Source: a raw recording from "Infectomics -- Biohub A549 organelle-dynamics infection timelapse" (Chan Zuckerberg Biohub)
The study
Live A549 human lung adenocarcinoma cells with a fluorescent organelle reporter and a viral-infection sensor are imaged over time on Mantis, a label-free and light-sheet microscope, to compare uninfected and flavivirus-infected cells. With this marker the archive lists uninfected (12 fields) and dengue virus, MOI 5 (12 fields).

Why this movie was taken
It is one uninfected control field (no virus or vehicle added). Top panel: fluorescence, green = TOMM20 (mitochondria), magenta = mCherry infection sensor. From general knowledge, not the record, such sensors are anchored in the endoplasmic reticulum and enter the nucleus once cut by viral protease. Bottom panel: label-free phase, same field, one plane. 0.168 µm per pixel, about 141 µm across. 32 frames, 24.9 min apart, 5 to 17.88 h after other wells of the plate were infected. Frames 5-6, 8, 24 and 26-28 are empty (black). Fluorescence is a projection that may not span the whole cell depth, with gamma 0.7 and fixed contrast; the brightest parts can saturate. No bleaching, drift or focus correction. Other fields of this well may overlap it. The field was not chosen for any event.

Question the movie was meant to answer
Without virus, how do mitochondria, sensor signal and cell shape and position behave over about 13 h, as a baseline for infected wells?

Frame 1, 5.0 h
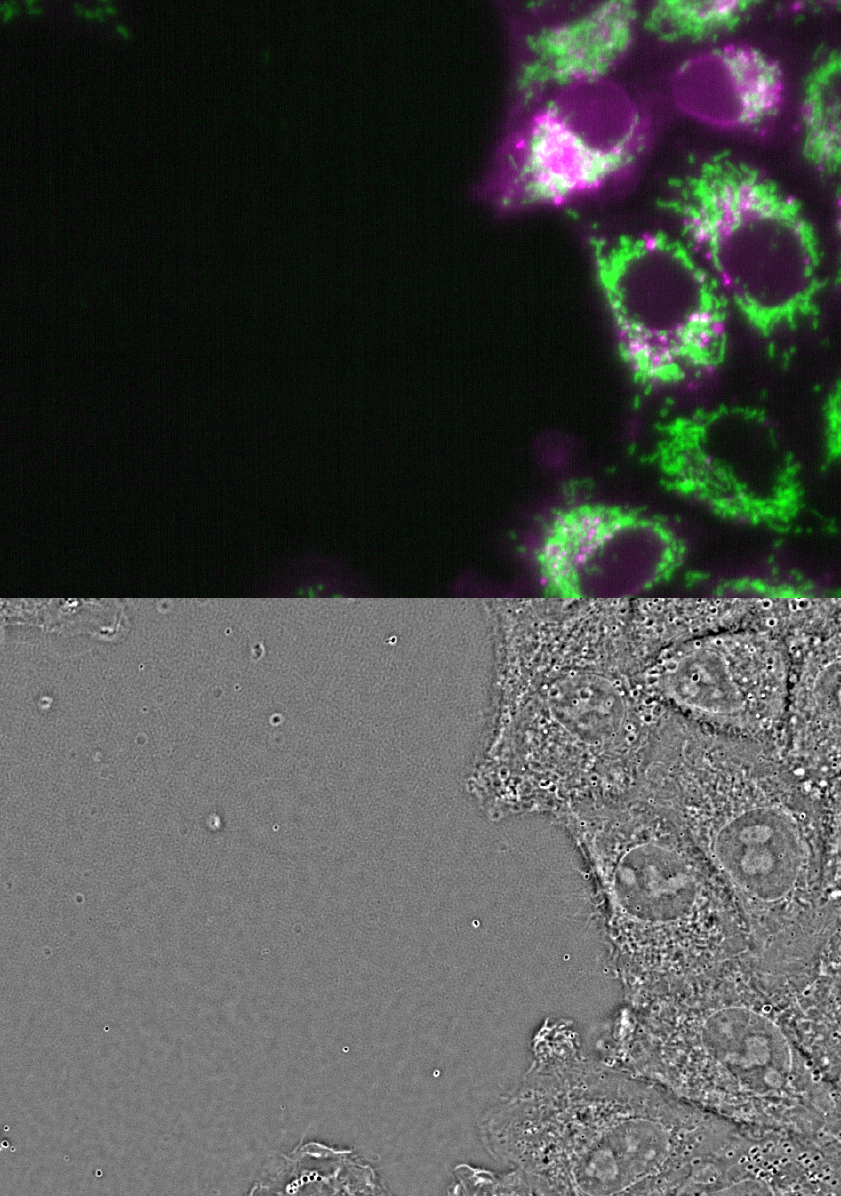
These A549 lung epithelial cells form the edge of an adherent sheet beside bare substrate, where they could spread, migrate or divide. TOMM20, part of the import complex in the mitochondrial outer membrane, marks a network that normally moves along microtubules and remodels by fission and fusion. The sensor should stay on the endoplasmic reticulum until a flavivirus protease releases its mCherry into the nucleus; with no virus here, the movie asks how much all this varies on its own.

At 5 h the cells look healthy: they lie flat and in contact, with smooth nuclear outlines and large nucleoli in phase, and none is rounded for mitosis. Short tubules and rods of mitochondria crowd around the nuclei, often thicker on one side, and thin out toward the periphery. Folded, ruffle-like margins on the lower cells suggest active edges, though one frame cannot show movement.

Sensor level differs greatly between neighbours. Most nuclei are dim, but two cells near the top have clear mCherry across the nucleus. Without virus, this probably reflects high expression, imperfect membrane retention or out-of-focus signal, so nuclear mCherry alone cannot prove infection. The bright perinuclear puncta may be sensor accumulating in lysosomes, where mCherry resists degradation, or aggregates.

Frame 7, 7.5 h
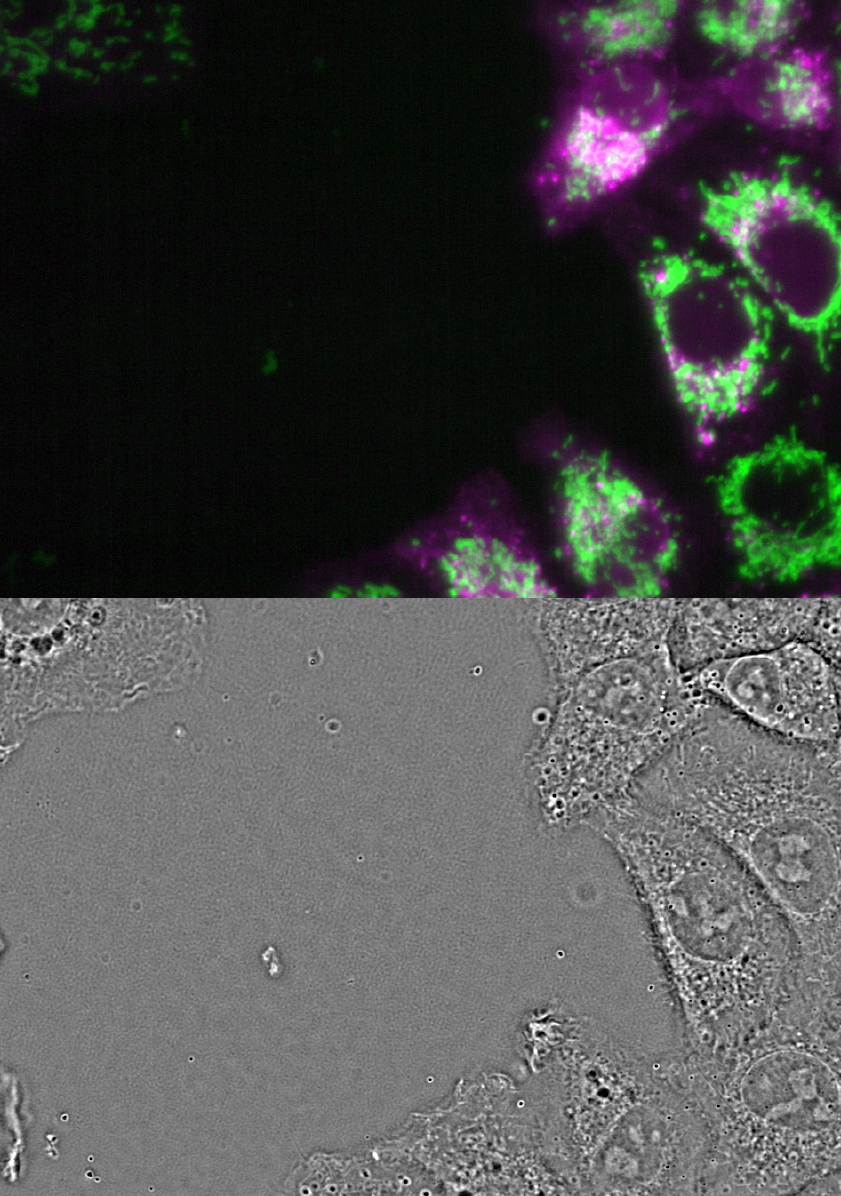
The sheet is advancing into the open space, but almost only along its lower margin. Debris and particles stuck to the substrate have shifted together by about 10 µm, so the field itself moved and makes the whole edge seem to retreat. Measured against them, the lower margin swept roughly 10 to 20 µm into the gap as a neighbouring cell's lamella came in beside the lowest cell. The lowest cell's nucleus followed by about 6 µm and the upper cell's by about 3 µm. The middle cell's taut margin did not advance; its nucleus slid about 4 µm along the edge.

Broad lamellae and ruffles lead the lower advance. The ruffles rose, flattened and re-formed, supporting the earlier guess of active edges; the likely driver is actin polymerization pushing the membrane, with ruffles forming where it fails to hold the substrate.

Mitochondria keep their short-tubule form but are rearranged: the lowest cell's cluster, already on the gap-facing side of its nucleus, stretched forward, and the low-sensor cell above gathered its own into a ring by 5.8 h. Microtubule transport and cell reshaping probably both contribute.

No additional nucleus gains strong mCherry, and the two bright ones show no progressive rise. No cell has rounded up or died.

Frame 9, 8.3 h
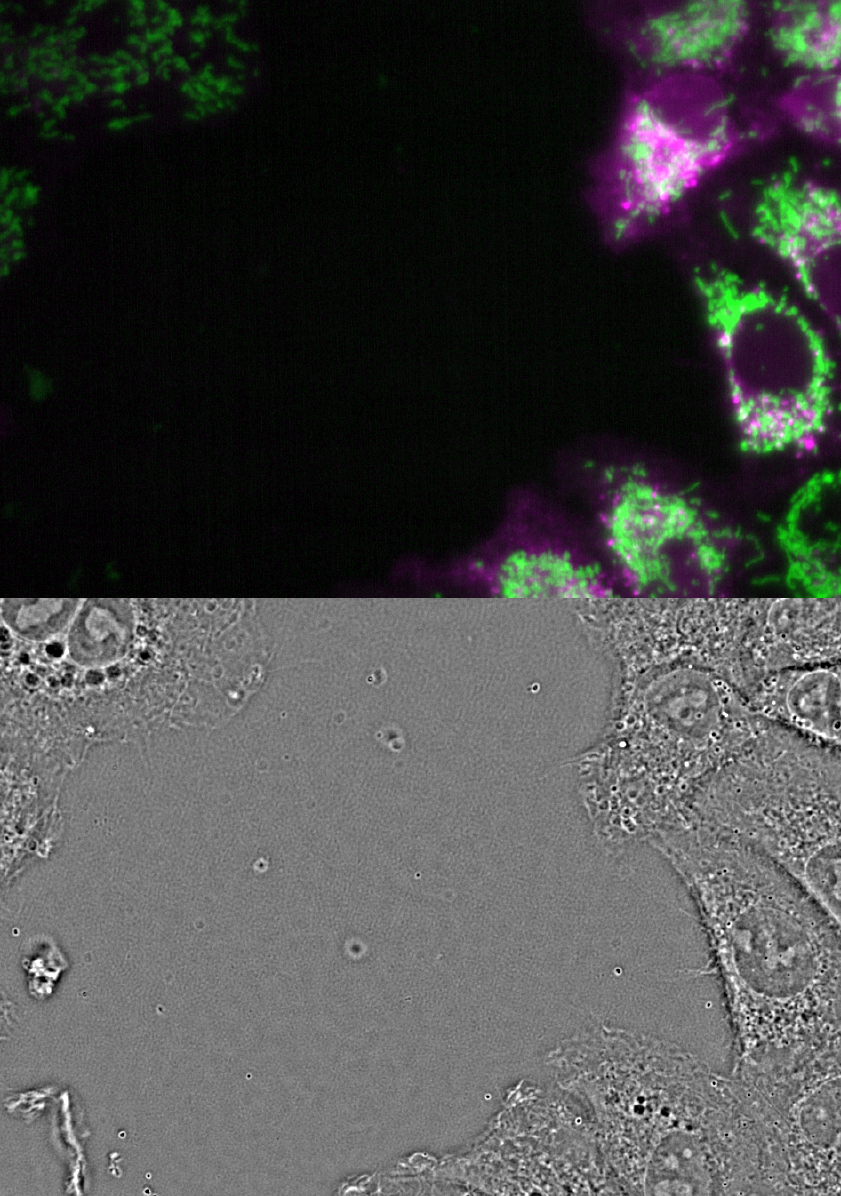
The sheet's advance remains uneven over these 50 minutes. The field shifted by about 11 µm again; measured against fixed substrate debris, the lower lamellae gained roughly 3 to 7 µm and the folded ruffle of the lowest cell flattened into a broad sheet, suggesting that the protrusion regained its hold. The upper edge cell gained only about 1 to 3 µm.

The middle edge cell did not follow. Its gap-facing margin stayed taut and slightly concave, with fine spikes that are probably retraction fibres or filopodia, and its nucleus slid about 3 µm along the edge. Contractile actin along that margin could explain this. Its mitochondria fanned out from the pole the nucleus left, though they remain short tubules; nuclear displacement and microtubule transport could both contribute.

The shift exposes more of the opposing cells, with a thin lamella facing the gap, dispersed mitochondrial rods and little visible sensor. The upper bright nucleus that remains in view shows no clear mCherry gain, so the uninfected sensor baseline holds.

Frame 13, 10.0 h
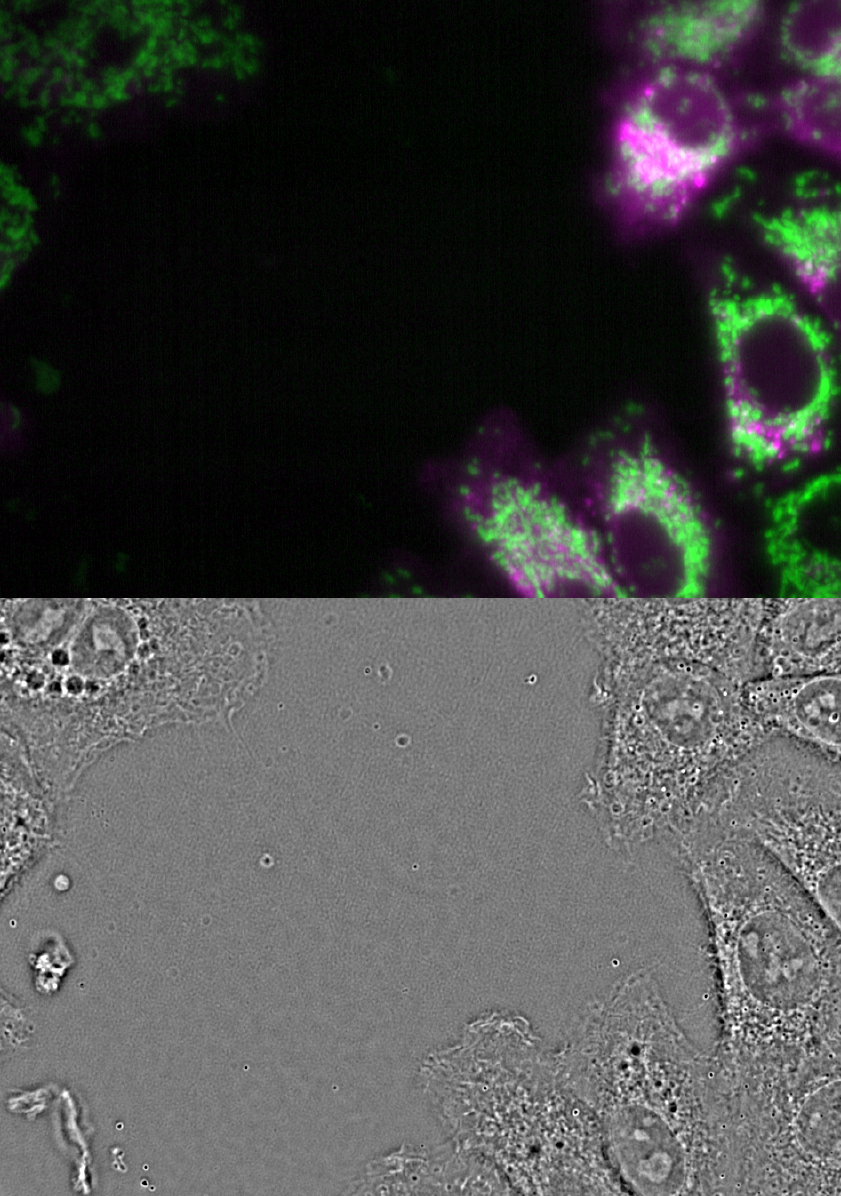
The two lower cells now lead the advance and are polarising toward the gap. Relative to substrate debris, the front of the droplet-containing cell gained about 8 µm and its neighbour's about 11 µm, while the one visible nucleus moved about 4 µm. The broad lamella of the droplet-containing cell narrowed into a tongue. Ruffles rose and flattened at its tip and on its neighbour at different times, suggesting repeated, locally controlled actin protrusion rather than one coordinated wave.

Mitochondria extended forward in both cells but remained behind the thin front; microtubule transport and cell elongation could both contribute. The middle edge cell stayed taut and concave, its nucleus sliding about another 2 µm toward the lower cells as its polar mitochondrial cluster spread into a more even ring. The upper cell barely advanced.

That upper sensor-rich cell keeps a brighter nuclear rim, consistent with sensor in the ER-continuous nuclear envelope, but mCherry inside is not rising. Softer focus at 10 h makes apparent mitochondrial merging unreliable as evidence of fusion.

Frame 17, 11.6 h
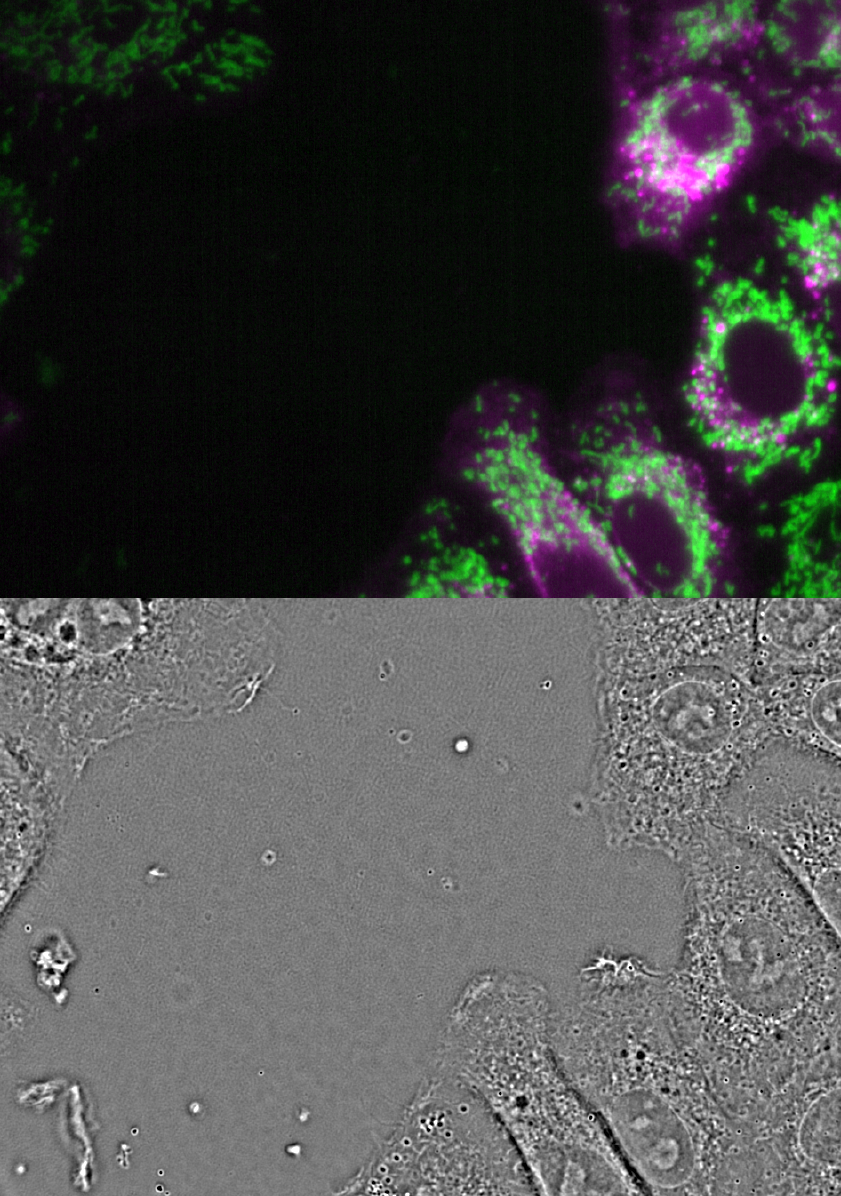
The two lower leaders have taken different shapes, and the cleft between the droplet-containing cell and the middle edge cell is closing. The droplet-containing cell spread its lamella sideways, raised a ruffle against the middle cell by 10.8 h, and now meets it over a broad front. Over the next two frames the middle cell lost its taut, concave margin and bulged about 4 µm into the gap. Contact may have shifted contractile tension from its free edge to a new junction, but a local burst of protrusion could do the same.

The other leader narrowed to a point, ruffled at its tip, then spread into a rounded tongue about 6 µm ahead. Its mitochondria streamed into the elongating body, while a third cell carrying granule clusters advanced alongside.

Mitochondria remain short rods now that focus is sharper, so the merging at 10 h was probably blur. The middle cell's sensor puncta spread along its gap-facing side, but its nucleus stays dim, and the upper bright nucleus shows no clear rise. The narrow leader's nucleus, coming into view, already holds diffuse mCherry at about the level of the droplet-containing cell's.

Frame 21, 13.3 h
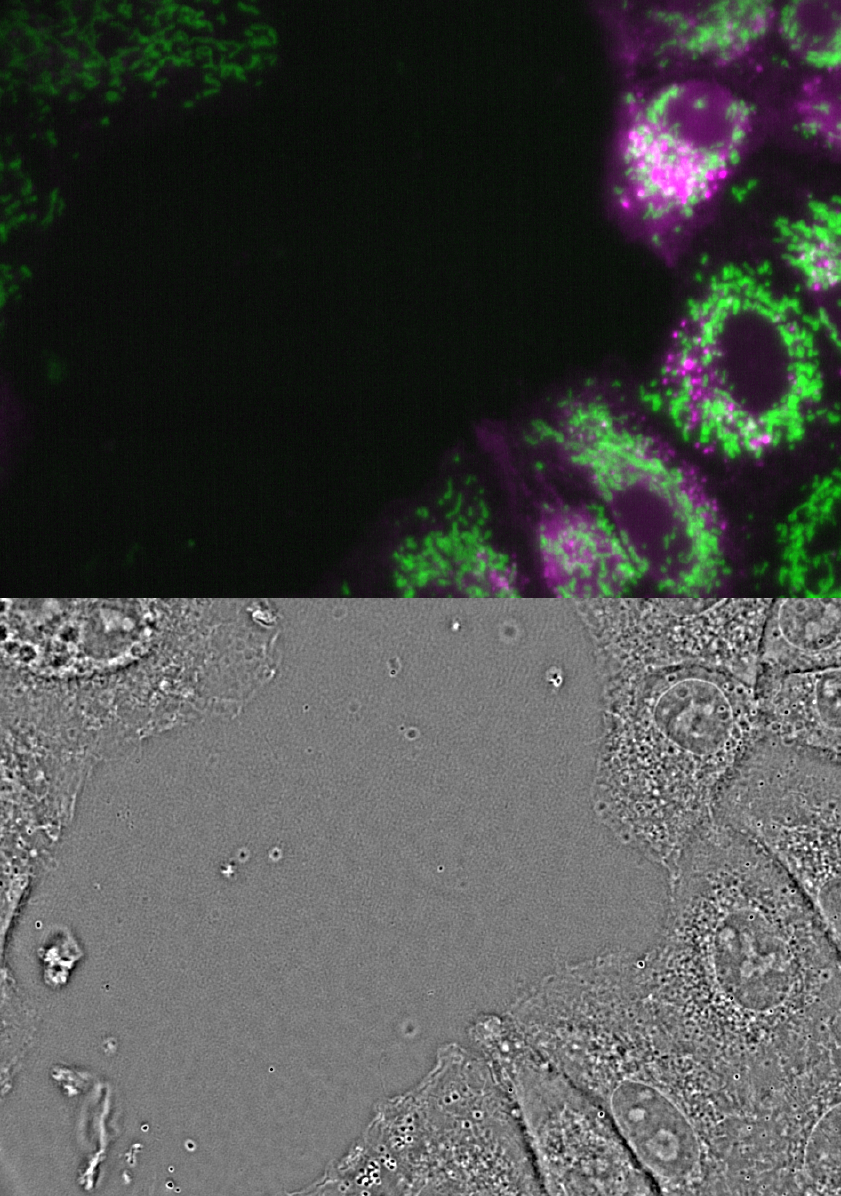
The narrow leader cell abandoned its advance by rounding up, most likely to divide. Still flat with a visible nucleus at 12.1 h, by 12.5 h it had become a refractile sphere tethered by radial retraction fibres. It was still rounded at 12.9 h, but by 13.3 h a slender cell lay along the same track, its thin tip pointing to the gap. Rounding and respreading within about 75 minutes fits mitosis, with a daughter returning along the adhesive fibres, which in other cells keep a memory of the interphase shape (PMC7614879). However, the body lay at the field's edge and no chromosomes or cytokinesis were visible. Interphase cells that lose part of their adhesion also round up on retraction fibres (PMC10165398), so transient detachment remains possible.

The droplet-containing cell spread into the vacated ground, its mitochondria fanning toward the former leader's side; lost contact and freed substrate could both promote this. The middle cell, now joined broadly to it, advanced about another 4 µm, keeping its mitochondrial ring and dim nucleus.

The respreading cell's compact mCherry signal probably reflects its thickness, so rounding must not be scored as infection.

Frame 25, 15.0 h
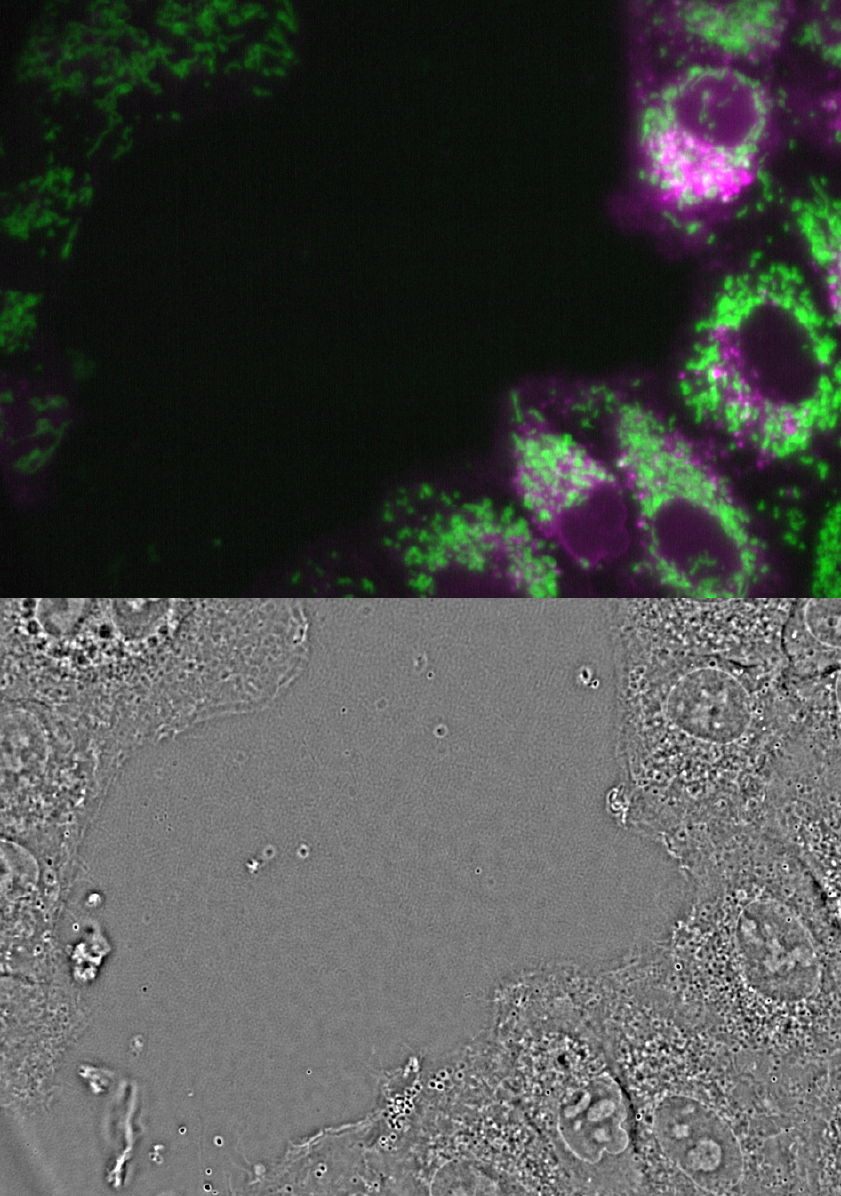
The slender cell that returned after the rounding has re-entered the sheet as a leader. Its tip surged about 8 µm by 13.7 h, then stalled and blunted while its nucleus followed by roughly 6 µm. This sequence suggests front protrusion, then contractile pulling of the cell body. Its mitochondria, still short rods, now fill the space between nucleus and front. Its nucleus is single and lobed, with large nucleoli. Lobing fits recent mitotic exit but also squeezing during migration, so division remains unproven.

The granule-laden third cell on its other flank, distinct from the droplet-containing cell, advanced about 6 µm behind a ruffled margin, carrying its granules forward. The opposing sheet also spread several micrometres, so both sides are narrowing the gap; the middle and upper edge cells barely advanced.

As the slender cell flattened, its compact mCherry dispersed, supporting thickness as the earlier cause. Its nucleus nonetheless shows diffuse mCherry and a faint rim, at about the level the former leader's nucleus held at 11.6 h and its droplet-containing neighbour's holds now. Imperfect retention or light from sensor above and below the nucleus is therefore a likelier source than mixing in mitosis.

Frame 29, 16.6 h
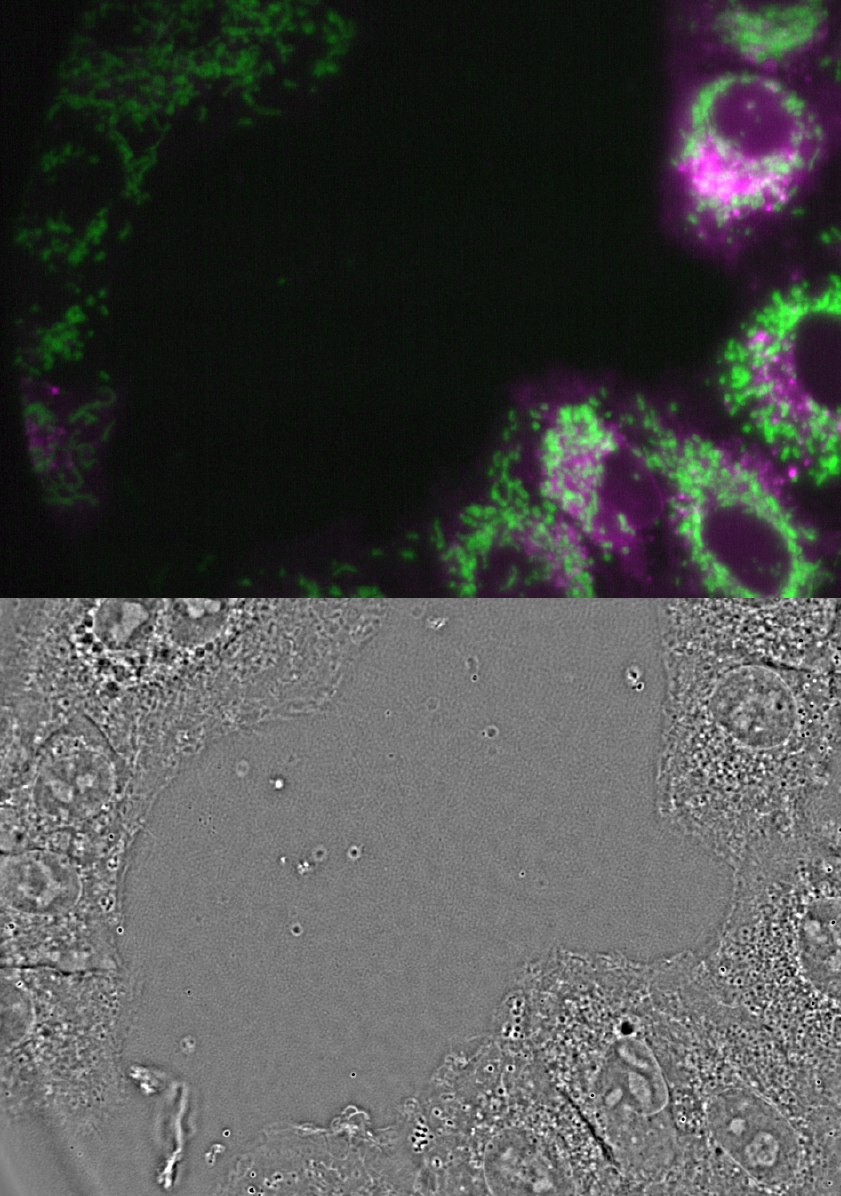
The slender leader's body has now caught up with its front. Against substrate debris, its nucleus moved about 8 µm toward the gap, outpacing roughly 4 µm of frontal gain. The nucleus also became elongated and creased, and mitochondria that filled the space ahead of it now lie mostly alongside. Contractile pulling through the crowded sheet probably drives the move and shapes the nucleus, so its earlier lobing is weaker evidence of mitosis. With no usable frames in between, steady and stepwise movement cannot be told apart.

The granule-laden third cell spread along its flank, sending mitochondria forward, while the lamella lower on this edge advanced roughly 4 to 8 µm behind a ruffle. The middle and upper edge cells stayed nearly still and the opposing sheet mostly paused, so the gap now closes chiefly through the lower cells.

The slender cell's nuclear mCherry is unchanged since 15.0 h and still matches that of the droplet-containing cell. A steady level argues against accumulating cleaved sensor and fits a fixed background of poorly retained or out-of-focus sensor.

